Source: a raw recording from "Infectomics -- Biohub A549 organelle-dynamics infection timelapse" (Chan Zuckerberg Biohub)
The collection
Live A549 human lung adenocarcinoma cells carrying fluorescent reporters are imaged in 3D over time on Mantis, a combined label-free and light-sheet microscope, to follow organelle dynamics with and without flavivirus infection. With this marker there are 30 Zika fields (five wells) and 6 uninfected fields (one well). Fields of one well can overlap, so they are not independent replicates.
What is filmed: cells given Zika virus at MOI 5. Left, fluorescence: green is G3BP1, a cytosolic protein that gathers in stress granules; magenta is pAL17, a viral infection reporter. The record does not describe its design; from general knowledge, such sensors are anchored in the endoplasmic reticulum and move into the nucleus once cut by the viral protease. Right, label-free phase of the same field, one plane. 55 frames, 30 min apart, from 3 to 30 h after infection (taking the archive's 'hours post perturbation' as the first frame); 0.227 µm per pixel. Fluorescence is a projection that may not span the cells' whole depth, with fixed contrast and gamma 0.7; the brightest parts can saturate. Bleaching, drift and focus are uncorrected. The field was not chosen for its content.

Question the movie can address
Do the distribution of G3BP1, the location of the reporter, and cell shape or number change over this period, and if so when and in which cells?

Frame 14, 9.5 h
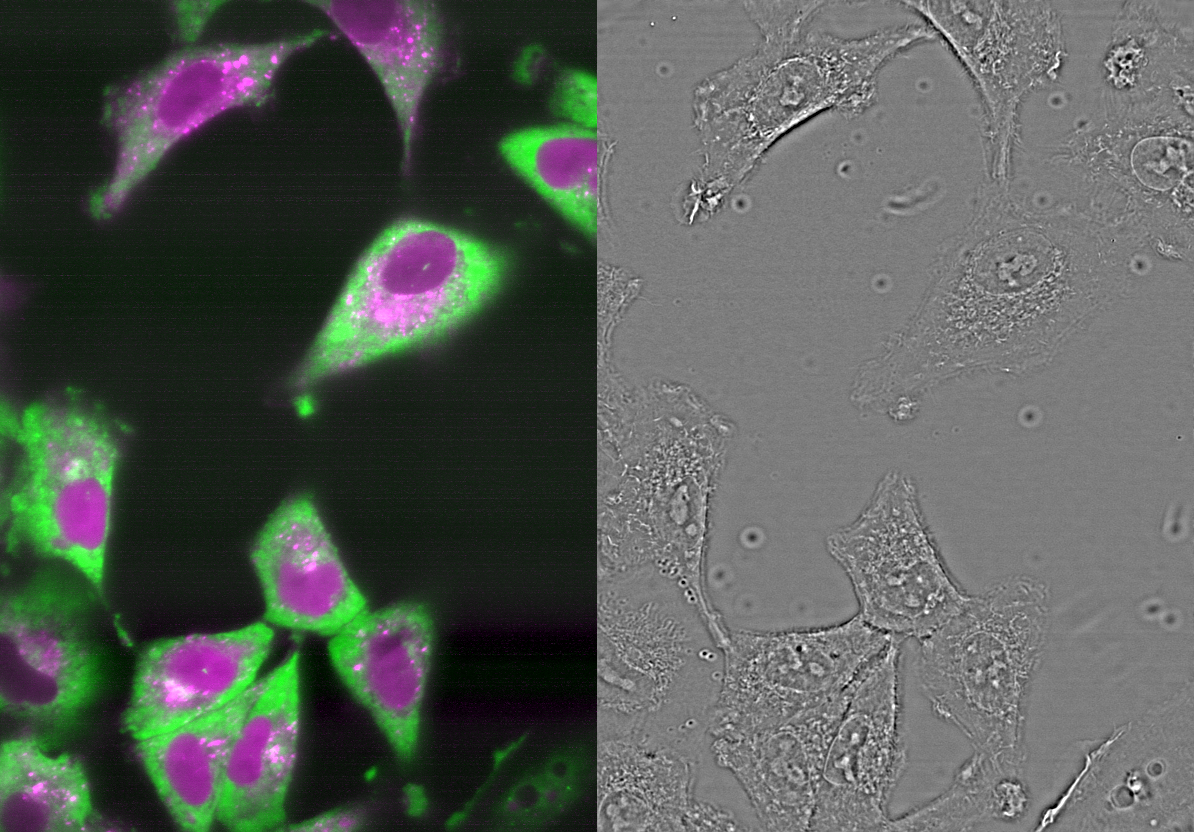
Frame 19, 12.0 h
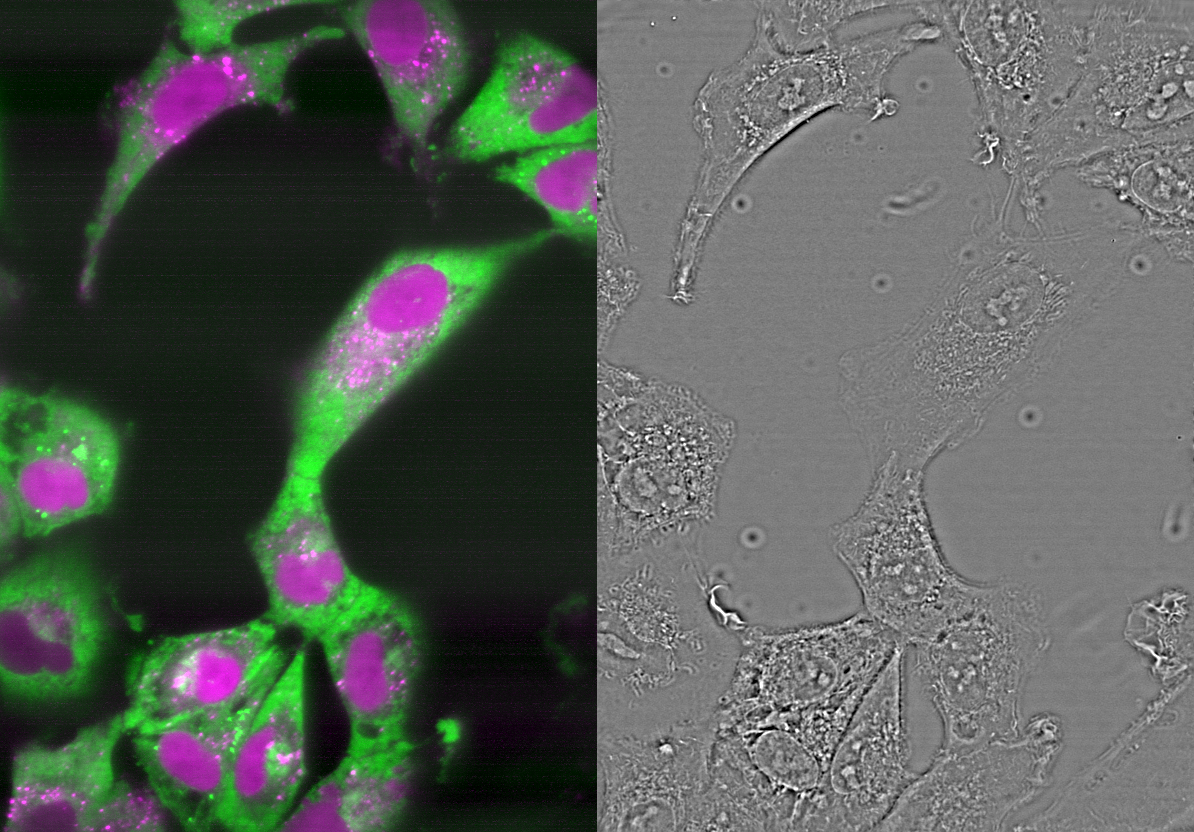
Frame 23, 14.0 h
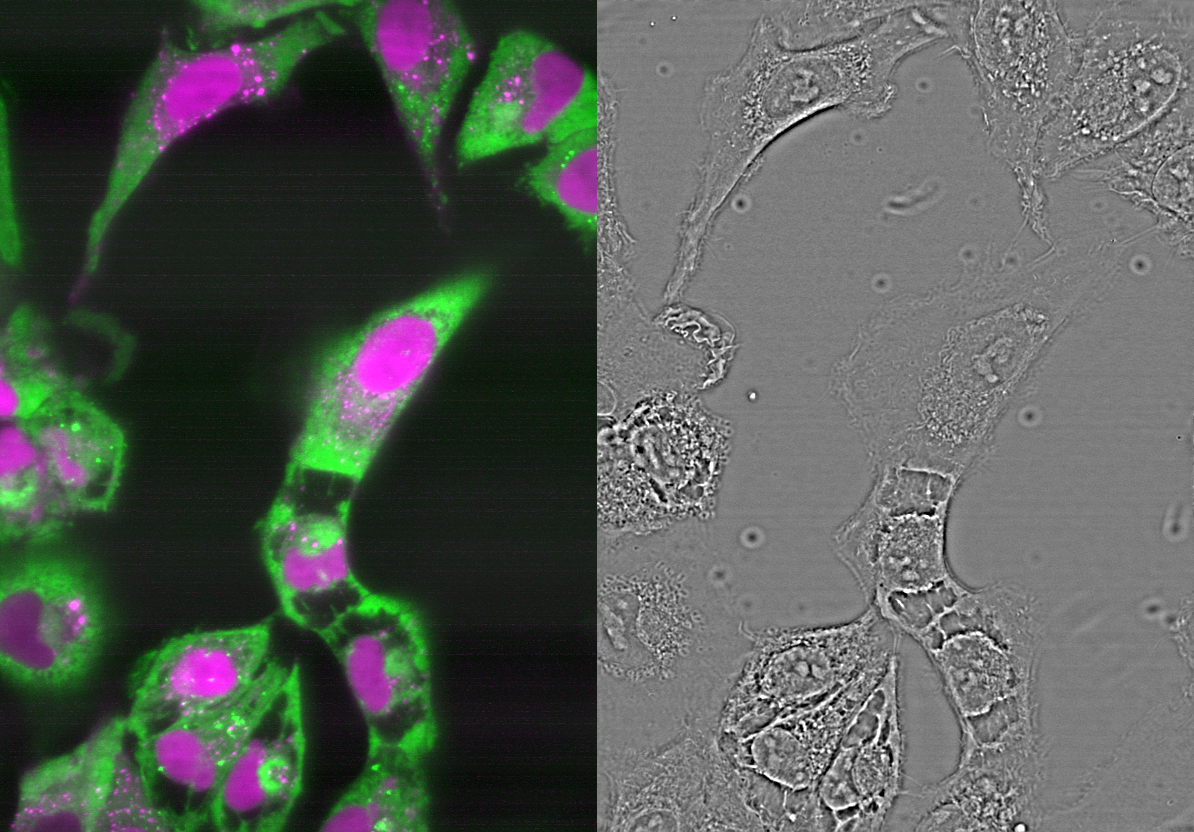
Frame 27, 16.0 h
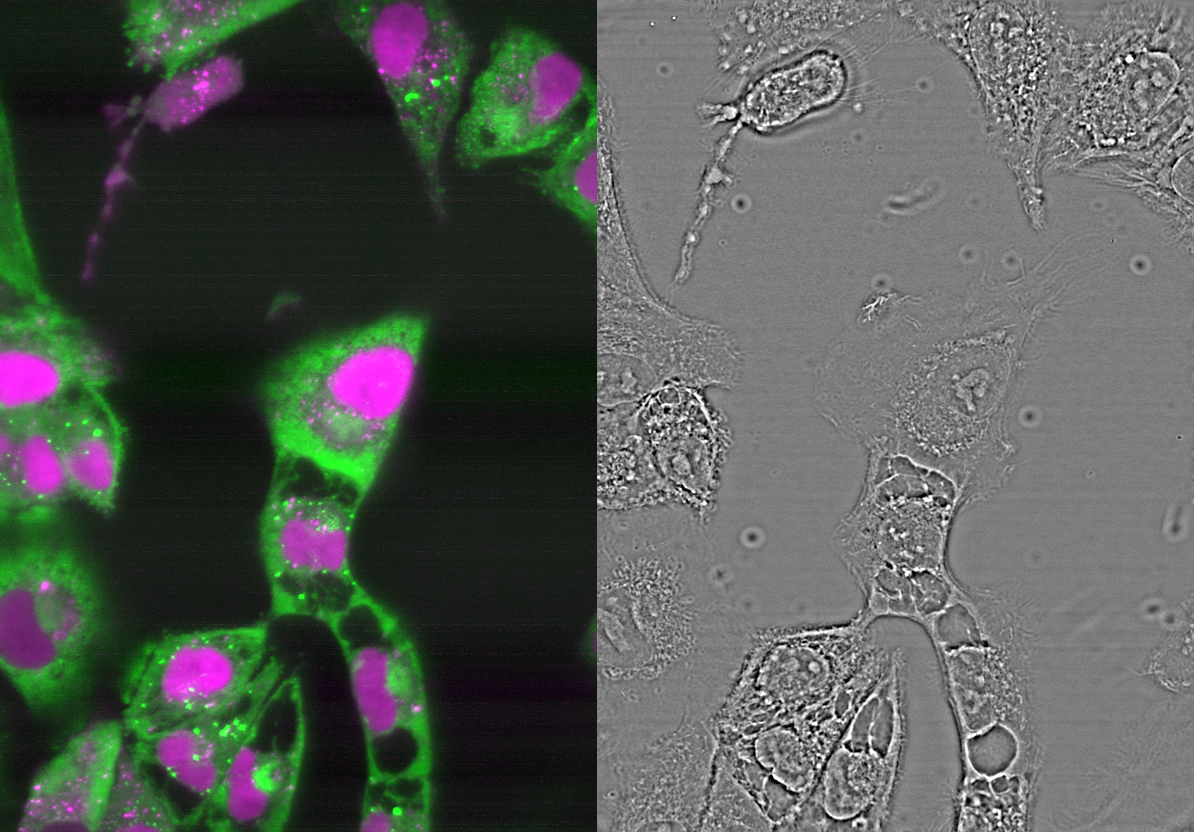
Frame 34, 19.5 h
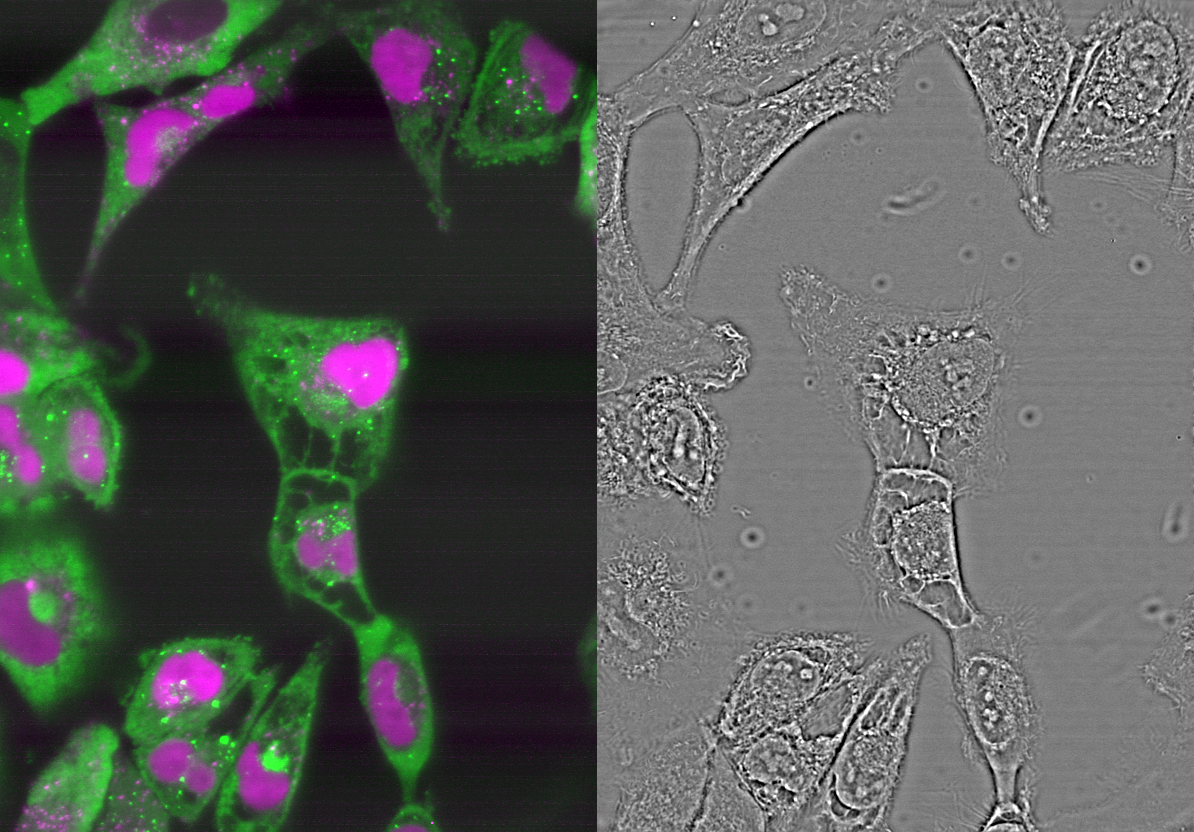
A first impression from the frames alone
A single giant G3BP1 assembly grows for about 10 h in a nuclear hollow that existed before it, and the cell survives. Seen: the nucleus is already indented at 9.0-9.5 h, when the hollow holds reporter puncta and no bright G3BP1. A pale G3BP1 pool occupies it by about 16-18 h. The pool sharpens and brightens into one compact body by 24-30 h, while reporter puncta end up around it. Known: classical stress granules are usually many, small and scattered; Golgi and centrosome often sit in such a hollow, and flavivirus replication membranes can gather there. Inference: G3BP1 condenses on or is captured by a pre-existing organelle hub, perhaps a replication centre, so the indentation comes first and the mass did not carve it.

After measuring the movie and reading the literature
Stress-granule protein fills likely Zika virus factory
In at least nine Zika-infected cells across four wells the protein G3BP1 forms one large body beside the nucleus, at a place and time that match the known viral replication compartment, although no viral marker was filmed to prove it.

No viral RNA, viral protein or ER marker was filmed, so what the body is remains inference. Its growth is seen. The large left cell has a hollow beside its nucleus by 8-9 h, crowded with reporter puncta and without bright G3BP1. A pale G3BP1 pool is measurable at 16 h, 1.24 times the surrounding cytoplasm, and reaches about 4 at 21 h. Area at a fixed threshold rises from 11 µm² at 18 h to 79 at 27 h, then stops. From 21 h the core largely saturates, and from about 25 h the cell sharpens, so the last step may be partly optical. The cell is intact when filming ends.

Two parts need correcting. First, the hollow does not last: as the body reaches full size the nucleus becomes nearly convex, solidity 0.88 to 0.97. The mass did not visibly carve that nucleus. Its early shape is cut by the image edge, so 'hollow first' rests on sight. In a second cell the dent starts before bright G3BP1 but deepens with it. Second, the case is not singular. By eye, at least nine cells in four of four infected wells have such bodies; none was noticed in two of two uninfected fields from one well. Two automatic detectors did not reproduce this difference, so it needs a blinded count. Uninfected cells do have indented nuclei with reporter clouds, so the hollow alone is not viral.

The likeliest identity is the known Zika replication compartment: one large body beside a bean-shaped nucleus, around the centrosome (PMC8699624, the nearest paper), growing and converging live (PMC10754076), one-sided in A549 cells (PMC13288479), with G3BP1 at replication complexes in fixed cells (PMC6613768). The low reporter and filled shape fit less well, and a G3BP1-viral RNA condensate is the main rival (PMC10830107).

What is left as possibly new is the time course in living cells. In two of three traced cells, in three events, body contrast dropped sharply within 30-60 min; in one it refilled. The focus measure rose in all three events, about twofold in two. The projection may not span the cell's depth, so the body could have left the imaged slab. No exchange with small granules was found over whole traces. Growth in the focal cell is less exposed, because most of it came before the focus change. Full z-stacks at short intervals with a viral or ER marker would decide it.

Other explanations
1. Giant stress granule or G3BP1-viral RNA condensate at a perinuclear site, about 18%. For: high contrast, filled shape, low reporter in the focal body; G3BP1-dependent condensation of ZIKV RNA is published. Against: granules coexist separately from the body in the C6 cell; pale onset without visible granule fusion in the focal cell. Tests missing: eIF3, poly(A) and viral RNA staining, cycloheximide.
2. Aggresome or Golgi/centrosome accumulation not specific to virus, about 8%. For: same location; bent nuclei with reporter clouds occur in uninfected cells too. Against: no compact G3BP1 body noticed in them. It overlaps the best explanation, since viral clusters acquire aggresome features in A549 cells.
3. Focus, rounding, projection or saturation as the whole explanation, about 4%. For: the cell comes into focus at about 25 h; the core saturates. Against: ratio about 4 by 21 h, before that change, with a fairly steady ring.
4. The mass carved the nucleus. Against in the focal cell: hollow first, straightening at peak mass. Possible in part in the second cell, whose dent deepens with the mass.

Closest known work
Nearest: PMC8699624 (passages read). In ZIKV-infected SNB19 cells most ER forms one large compartment by 24 h in 79% of infected cells (toroidal 60%, spherical 19%), with the nucleus typically bean-shaped beside it and centrosome and Golgi associated. Same: place, timing, nuclear shape. Differs: no G3BP1 in the passages read; another cell line; staining of fixed cells in those passages.
PMC6613768 (passages read): G3BP1 localises with dsRNA and NS5, co-purifies with replication complexes and colocalises with E protein in Huh7 at one day, MOI 5. Same: G3BP1 at ZIKV replication sites. Differs: fixed, no time course of growth or loss.
PMC10754076 (passages read): live imaging of ER clusters converging into perinuclear compartments of 50-300 µm². Differs: ER marker.
PMC13288479 (passages read): ZIKV/WNV vesicles cluster on one side of the nucleus in A549, aggresome-like. Same cell line and place; G3BP1 stained as a granule marker, in WNV.
PMC13517270 (passages read): NS3 alone builds a similar spherical body; no G3BP1 in the passages read.
PMC10830107 (passages read): G3BP1-dependent condensation of viral RNA including ZIKV; the rival mechanism.
PMC5225315, PMC9640912, PMC8857493: abstract openings only.
Left as new: only the live time course of G3BP1 in such bodies, in 3 traced cells.

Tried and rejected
Automatic detection of compact G3BP1 bodies, twice: it found true cases but also bright neighbours, cell corners and dying cells. Hits in uninfected fields equalled or exceeded infected ones (from 12 h, 651 and 580 in uninfected; 335, 631, 485 and 602 in infected; similar). These are negative results for an unbiased count, and the infected-only claim rests on eye. Red/green nuclear segmentation before about 18 h included the reporter-filled hollow; G3BP1-dark segmentation replaced it. First mass tracking picked neighbouring cells early, replaced by hand-guided positions; the C6 trace also has an early jump (1.08 to 2.48 at 13.5-14 h) and falls (2.14 to 1.14 at 15-15.5 h, 2.93 to 2.04 at 21-21.5 h) that may be tracking error, and I did not count them. Early rows of a check that returned no position are unused. Reciprocal exchange with small granules: no correlation. Not opened: B6 and two control fields.

